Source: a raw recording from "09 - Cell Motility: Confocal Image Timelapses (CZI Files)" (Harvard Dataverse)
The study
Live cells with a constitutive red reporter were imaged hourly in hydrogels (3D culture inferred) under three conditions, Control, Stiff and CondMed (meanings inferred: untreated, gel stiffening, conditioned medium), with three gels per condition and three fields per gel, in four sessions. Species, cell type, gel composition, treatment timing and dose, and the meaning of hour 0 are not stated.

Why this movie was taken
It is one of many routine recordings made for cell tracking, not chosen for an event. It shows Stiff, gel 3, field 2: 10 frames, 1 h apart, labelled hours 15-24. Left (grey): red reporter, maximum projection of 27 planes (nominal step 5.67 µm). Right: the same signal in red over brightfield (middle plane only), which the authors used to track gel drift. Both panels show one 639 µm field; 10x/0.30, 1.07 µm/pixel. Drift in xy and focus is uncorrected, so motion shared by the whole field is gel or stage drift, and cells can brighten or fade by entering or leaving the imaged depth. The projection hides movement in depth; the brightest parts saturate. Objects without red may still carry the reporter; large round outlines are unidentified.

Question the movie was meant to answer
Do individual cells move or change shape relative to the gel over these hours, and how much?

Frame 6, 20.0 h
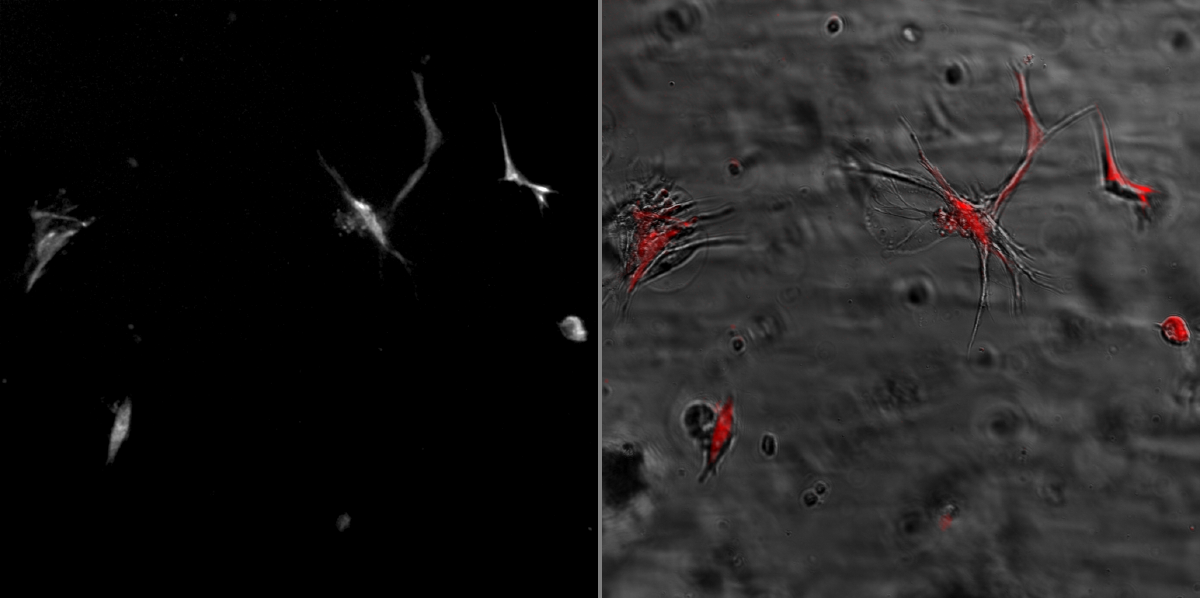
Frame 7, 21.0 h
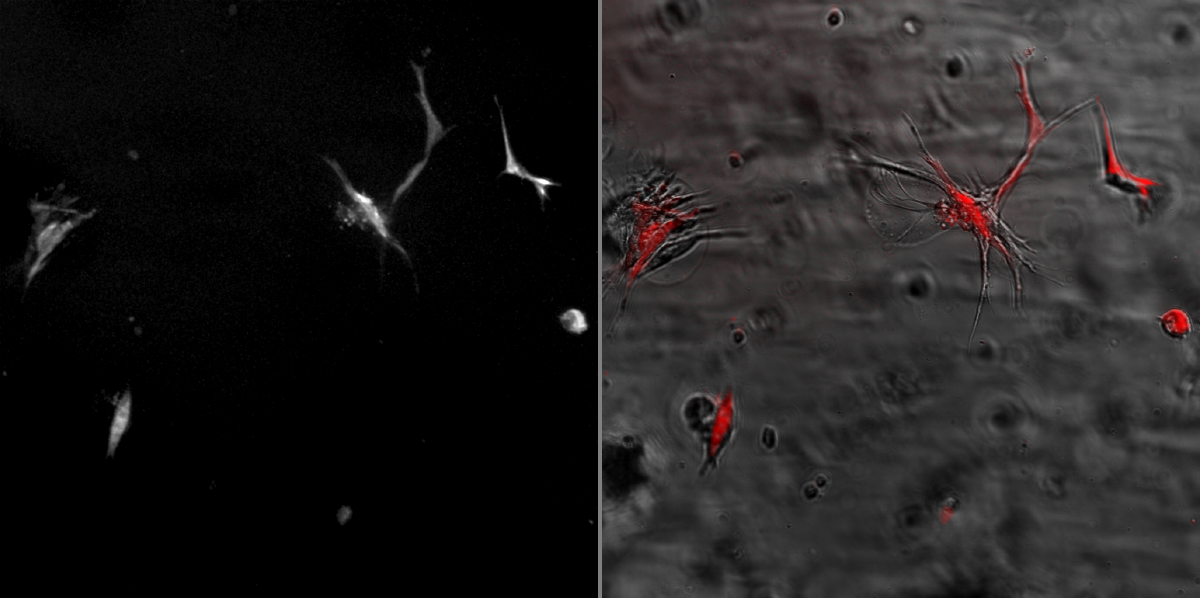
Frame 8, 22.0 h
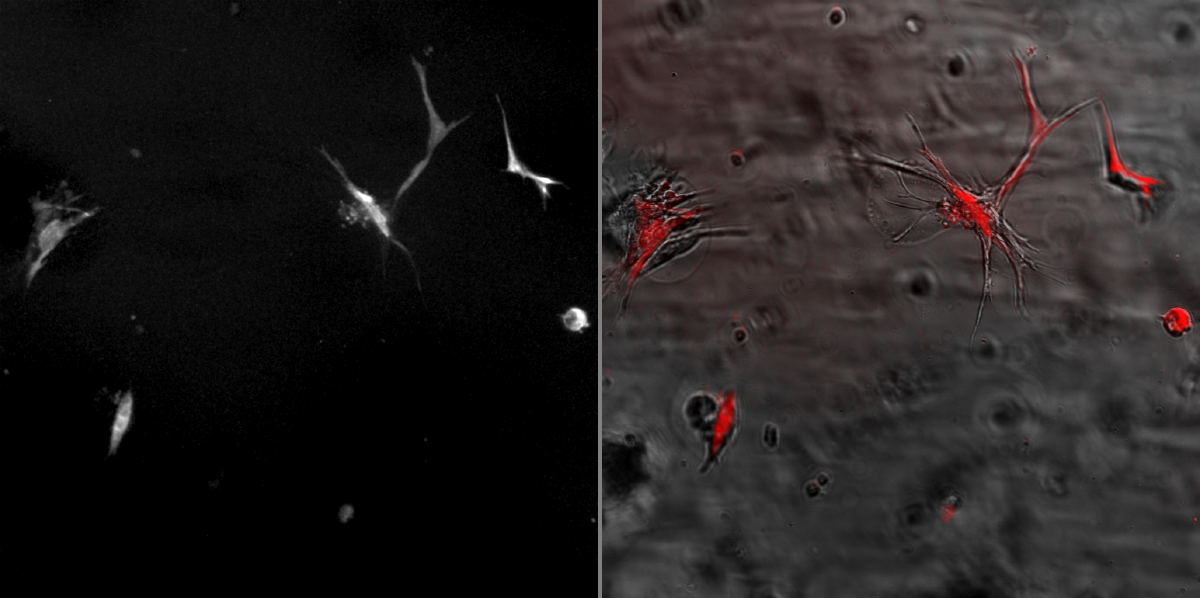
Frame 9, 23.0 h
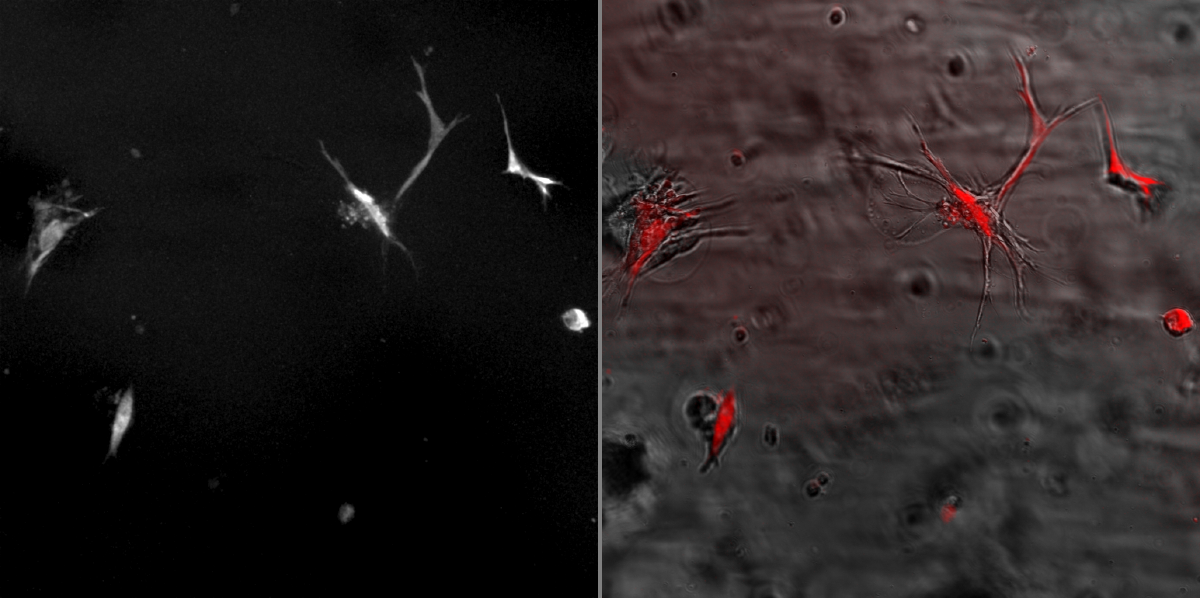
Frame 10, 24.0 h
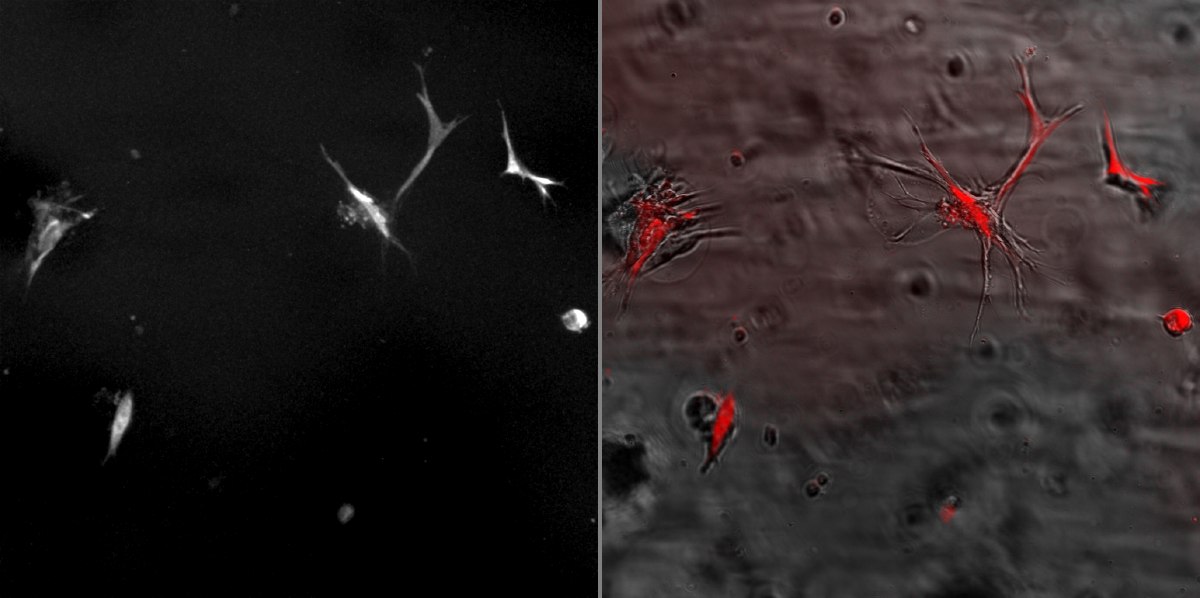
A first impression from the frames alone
Two apparently joined cells separate within one hour, and both ends shorten. Seen: the limb's process ends at or over the angular cell's long tip through 23 h. At 24 h it ends bluntly about 18 µm back, the angular cell's reporter tip is about 6 µm shorter, and a small nub sits on that arm. Shared drift has almost stopped by then, and the nearby gel is equally sharp. Known: arms under contractile tension recoil when an adhesion or cell contact fails. Inference: a contact or adjacent adhesion gave way. Unequal retraction may reflect different tension or different anchorage along each arm. Contact before release is unproven because the projection hides depth.

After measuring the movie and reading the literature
Two neighbouring cell arms shorten together
Two long cell arms that met at one corner in the flat image were found apart and shorter an hour later, while the cell bodies did not move; this is most simply ordinary arm retraction, and whether the arms had really been joined is untested.

The claim that needs most support, that two cells were joined and then broke apart, cannot be tested here. The red image is a depth projection, the brightfield is one plane, and frames are an hour apart. Either excerpt could make crossing arms look joined, or hide a bridge that has tilted out of plane. Two available tests came out against it. The bridge's brightfield fringes are 6-7 px apart but the neighbour's arm fringes are 12-13 px apart to within about 10 px of the corner, suggesting different depths, though the scale is uncalibrated. And neither cell body recoiled by more than about 0.3 px when the arms shortened.

What is seen is one event. A branched cell sends a side process towards the tip of an angular neighbour's arm. At 20-23 h they meet clearly in projection. At 24 h the process is about 12 µm shorter, leaving a gap of about 17 µm to the old corner. The neighbour's red tip is about 5 µm shorter, and its out-of-focus brightfield body retreats by about 15-20 µm, leaving a thin thread. The supposedly unequal retraction is thus insecure. Whole-field drift and focus are excluded for that hour: gel correlation is 0.98-0.99 and drift 0.6 px.

The longer history weakens the story. With the bridge realigned at each hour, its end was as short at 18 h as at 24 h and long again by 20 h, while the arm remained. Early drift and changing focus may cause some of this, but the process may also simply extend and withdraw. The join was therefore not steady through 23 h; it is clear in 4 of 10 frames.

None of 5 other movies showed joined arms separating, in the frames viewed. One, a Control gel, showed a process with no visible partner withdrawing about 20-24 µm between 23 and 24 h and leaving a bead. Partner and stiffening are thus not needed for such retraction. Red background rose from 22 h in 6 of 6 movies, so a shared disturbance is possible, but overall shape change did not rise.

The record does not mention the event and no source paper was found. The nearest work opened describes fibroblasts in 3D collagen extending and retracting arms without travelling (PMC2764386); separation of touching cells under tension is known in neural crest (PMC5988567). I judge this ordinary process retraction, with a failed contact or anchorage as a possible, unproven trigger. Nothing new is left beyond one instance. Original z-planes at 17-24 h would decide whether the tips ever touched.

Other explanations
1) Independent retraction of processes that only cross in projection (about 40%). For: fringe mismatch, the bridge's earlier waxing and waning without the arm, partnerless retraction in a Control gel. Against: both change in the same hour.
2) The shadow beside the upper arm is the distal part of the limb's own faint process, which turned the corner and withdrew; the angular cell barely changed (about 13%). For: the bridge's lower fringe curves into the arm's fringe; the shadow axis departs from the red axis (offset about 3 px below, 7 px at row 108); the shadow goes while red in rows 112-120 persists. Against: the red tip also shortened by 5 µm.
3) Local change of depth, hiding an intact bridge in the single brightfield plane (about 7%). For: the end also faded at 16-18 h and returned. Against: at 24 h the gel is stable and the remaining bridge is sharp with a blunt end.
4) A session-wide disturbance acting as trigger with any of these. For: red background rises from 22 h in 6 of 6 movies, and the Control retraction falls in the same labelled hour. Against: no rise in overall local shape change in that hour in 6 of 6 movies.

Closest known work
Nearest opened: PMC2764386 (passages): human ocular fibroblasts in 3D collagen extend and retract protrusions on the spot, imaged every 10-20 min. Same: arms change while the body stays. Differs: collagen, known cells, no shared corner described in the passages read.
PMC5988567 (passages): colliding neural crest cells build tension across the contact and separate. Same: separation of touching cells, if contact was real here. Differs: fast sampling, measured force, cells then migrate away.
PMC6863396 (passages): rear retraction of migrating cancer cells in 3D. Differs: migrating cells.
Search results only: PMC4552721, PMC4398973, PMC4229650, PMC6997949.
Left as new: nothing beyond one instance in an unnamed cell type.

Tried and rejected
My first reading, that the corner was stable over eight intervals before breaking, is withdrawn: the bridge's end fades at 16-18 h (already hinted at). Whole-field focus or drift at 24 h: rejected. Background haze as cause of the loss: the brightfield loss is independent of red haze. Body recoil: tested, none seen, against the tension idea. Field-wide burst of shape change at 24 h: tested in 6 movies, none. Fringe spacing as a depth test: came out against contact, but is uncalibrated. Duplicated frames: none seen.

